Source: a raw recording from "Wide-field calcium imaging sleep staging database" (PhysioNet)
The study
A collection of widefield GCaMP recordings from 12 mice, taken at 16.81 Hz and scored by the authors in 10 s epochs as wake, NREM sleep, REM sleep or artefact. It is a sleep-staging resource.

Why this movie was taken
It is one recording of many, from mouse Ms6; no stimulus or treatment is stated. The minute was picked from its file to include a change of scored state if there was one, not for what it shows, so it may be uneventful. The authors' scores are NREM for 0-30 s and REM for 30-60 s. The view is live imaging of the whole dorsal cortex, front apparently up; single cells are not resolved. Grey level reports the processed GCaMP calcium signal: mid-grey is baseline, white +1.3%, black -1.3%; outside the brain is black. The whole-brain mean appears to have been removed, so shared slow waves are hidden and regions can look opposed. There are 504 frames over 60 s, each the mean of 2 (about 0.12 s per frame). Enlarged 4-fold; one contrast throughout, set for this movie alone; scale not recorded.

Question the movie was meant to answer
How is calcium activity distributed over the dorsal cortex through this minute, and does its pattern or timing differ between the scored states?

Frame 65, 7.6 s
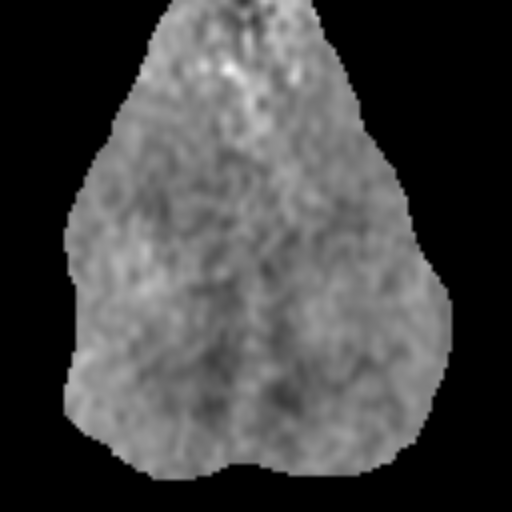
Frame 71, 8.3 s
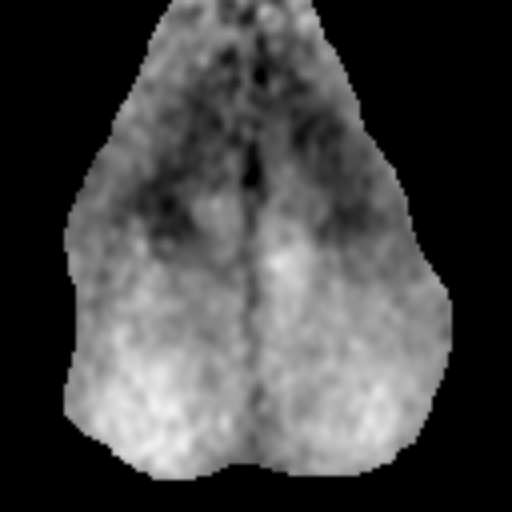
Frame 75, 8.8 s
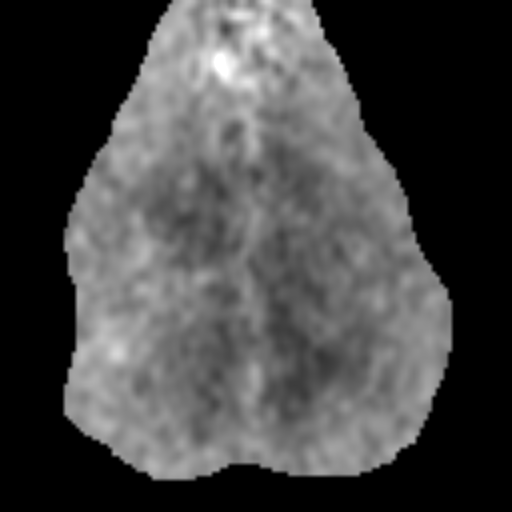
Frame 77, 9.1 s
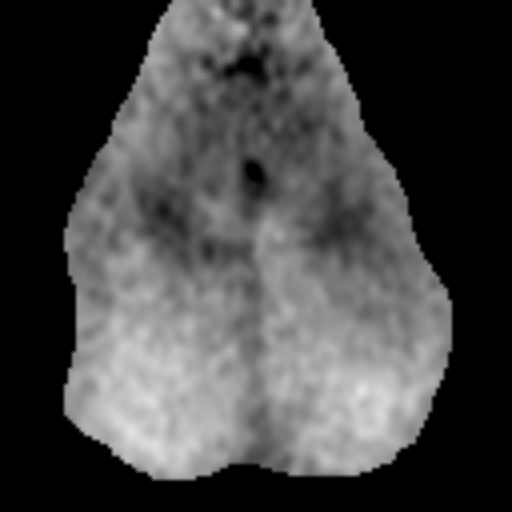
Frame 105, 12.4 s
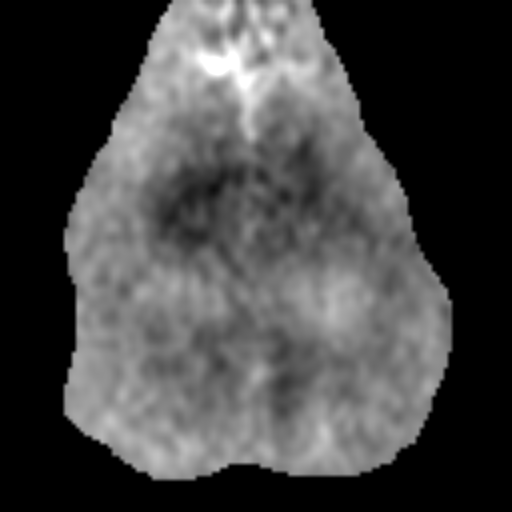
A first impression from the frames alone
Two different posterior highs: a brief lateral-visual one in both states and a lasting paramedian one near and in REM. Seen: highs at 8.3, 8.5, 10.3 and 11.9 s (NREM) are centred on lateral visual cortex and fade in under a second. Highs at 29-32, 37.6-39.2 and 57.7-59.9 s are paramedian and last seconds. REM also has broad or lateral-visual highs at 42.2-42.7 and 51.1-51.3 s. Inference: the posterior-high layout may combine a fast visual mode, present in both states, with a slower retrosplenial mode that marks the REM side of the minute. Thalamic input to visual cortex and hippocampal or cholinergic drive to retrosplenial cortex are possible separate sources, but neither is recorded.

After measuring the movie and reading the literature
Fast posterior waves ride a slow medial shift
In this minute of mouse sleep none of the 31 brief brightenings picked out in side visual cortex left the area near the midline unlit, and what mainly separates the two bright patterns is a slow midline-side level that is low in non-REM sleep and high near and in much of REM, a shift already described in print.

What could not be tested comes first: mean-restored data, haemoglobin signals, atlas borders and more than two mice. In the second mouse the NREM-REM movie went against the slow finding.

The picture the first reader described is there. At 8.3-11.9 s lateral visual cortex is brighter than the paramedian strip (0.80% against 0.40% at 8.3 s); at 29-39 s and 57-60 s the order is reversed (0.63% against 1.10% at 57.7 s). Slow paramedian-minus-lateral activity turns positive at 27.0 s, lapses at 41.7 s and returns at 51.4 s. It thus precedes the scored REM epoch and is not continuous within it. The hemispheres agree (r 0.91), and all 64 ROI placements give the same REM-NREM sign.

The separate fast lateral mode is not supported in this movie. Of 31 peaks picked on the lateral trace, none left the paramedian region behind. In the 8-13.5 s burst, lateral rises of 0.92, 0.73, 0.91, 0.48 and 0.45 came with paramedian rises of 0.83, 0.61, 0.84, 0.44 and 0.78. Injected lateral-only bumps were separated from injected broad bumps by the same measure. So the NREM highs look lateral mainly because the medial baseline is low. Three results count against full equality: four of five burst events lean lateral, lateral-picked REM peaks lean lateral in 9 of 10, and lateral cortex leads slightly in 6 of 6 REM blocks. The lead is reversed in Ms6_fc3. Lateral-only events do occur in the five other movies (2 to 9 each), so I claim nothing beyond Ms6_fc9 for this part.

The slow tilt repeats in both other REM movies of Ms6 and is absent as a lasting tilt in Ms6_fc12. In Ms5 it is reversed in one movie and, in the other, positive but mixed with vessel-shaped wake signal.

Processing could matter. Uniform mean subtraction cannot create a two-region difference; weighted regression could. Frame averaging cannot make a slow shift but hides short lags. One transition in a one-minute excerpt cannot separate state from drift. Sinus traces explain 11% of the tilt and leave 0.22 of 0.30, so a vascular share remains possible.

The record has no paper, and the authors' paper was not found. PMC9653484, opened, already reports retrosplenial cortex least active in NREM and most active in REM, sub-second visual-retrosplenial events, and their increase before REM. What is left is a caution: raw maps of brief waves mix their rise with a slow baseline. Cause is untested. The result is ordinary.

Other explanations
1. Separate fast lateral-visual mode (first reader). For: raw maps, and the against-list above; lateral-only events exist in all five other movies. Against in this movie: 0 of 31 lateral-only, control. About 20%: a lateral bias within a broad event, particularly in REM, is not excluded.
2. One posterior component of varying amplitude. For: posterior PC1 carries 44% of variance and loads on both (r 0.90 LV, 0.96 PM). Against: PM-LV reverses for many seconds on both sides. About 10%.
3. Blood-volume or vessel residue in the slow part. For: sinus brightens in the same slow map; REM blood volume rises are large (PMC7758068, abstract only); vessel pattern in Ms5_fc3 wake. Against: sinus traces explain 11% of PM-LV and 0.22 of the 0.30 state difference remains. These are proxies, not a haemoglobin signal. Partial contribution about 25%; sole cause about 5%.
4. Processing. Uniform mean subtraction cannot alter PM-LV; weighted pixelwise regression could. Two-frame averaging cannot make a seconds-long shift but can hide lags under 0.12 s. The excerpt holds one transition, so slow drift unrelated to state could give the contrast. The decisive test, unsubtracted data with haemoglobin channels, cannot be run here.

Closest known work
PMC9653484 (opened; passages, not figures). Same: mouse widefield GCaMP with global signal removed by regression; retrosplenial cortex the most active region in REM and the least in an otherwise uniform NREM map (Fig. 1e by text); PC1 mainly visual plus retrosplenial, events 0.92 s (Fig. 3); REM-like pattern transient in NREM (Fig. 5) and increasing over the 20 s before REM (Fig. 6); changes within REM, higher in phasic REM. Differs: in the passages read, no lateral-against-medial rise within single events and no split of fast rise from slow level; it reports REM spread starting in retrosplenial cortex, whereas the lag here points lateral first (not repeated in Ms6_fc3). Left as new: only the rise-versus-baseline correction.
Not opened, abstract openings only: PMC7758068 (blood-volume rises in NREM and REM, for the vascular rival); PMC8219679 (hippocampus-retrosplenial theta in rat REM); PMC11116703 (group ICA, retrosplenial role in anaesthesia).

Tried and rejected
Duplicate frames: none. Posterior PCA: no clean lateral-visual component. ROI choice: slow sign unchanged in 64 of 64 placements. Sinus regression: reduces 0.30 to 0.22. My first wording, equal rises at zero lag, was rejected as too strong: equality depends on the peak-picking trace and REM has a sub-frame-scale lateral lead. Generalisation to mouse Ms5: failed in the NREM-REM movie. Ms10, Ms12 and Ms5_fc2 not opened (five-movie limit). Unsubtracted and haemoglobin data: unavailable.

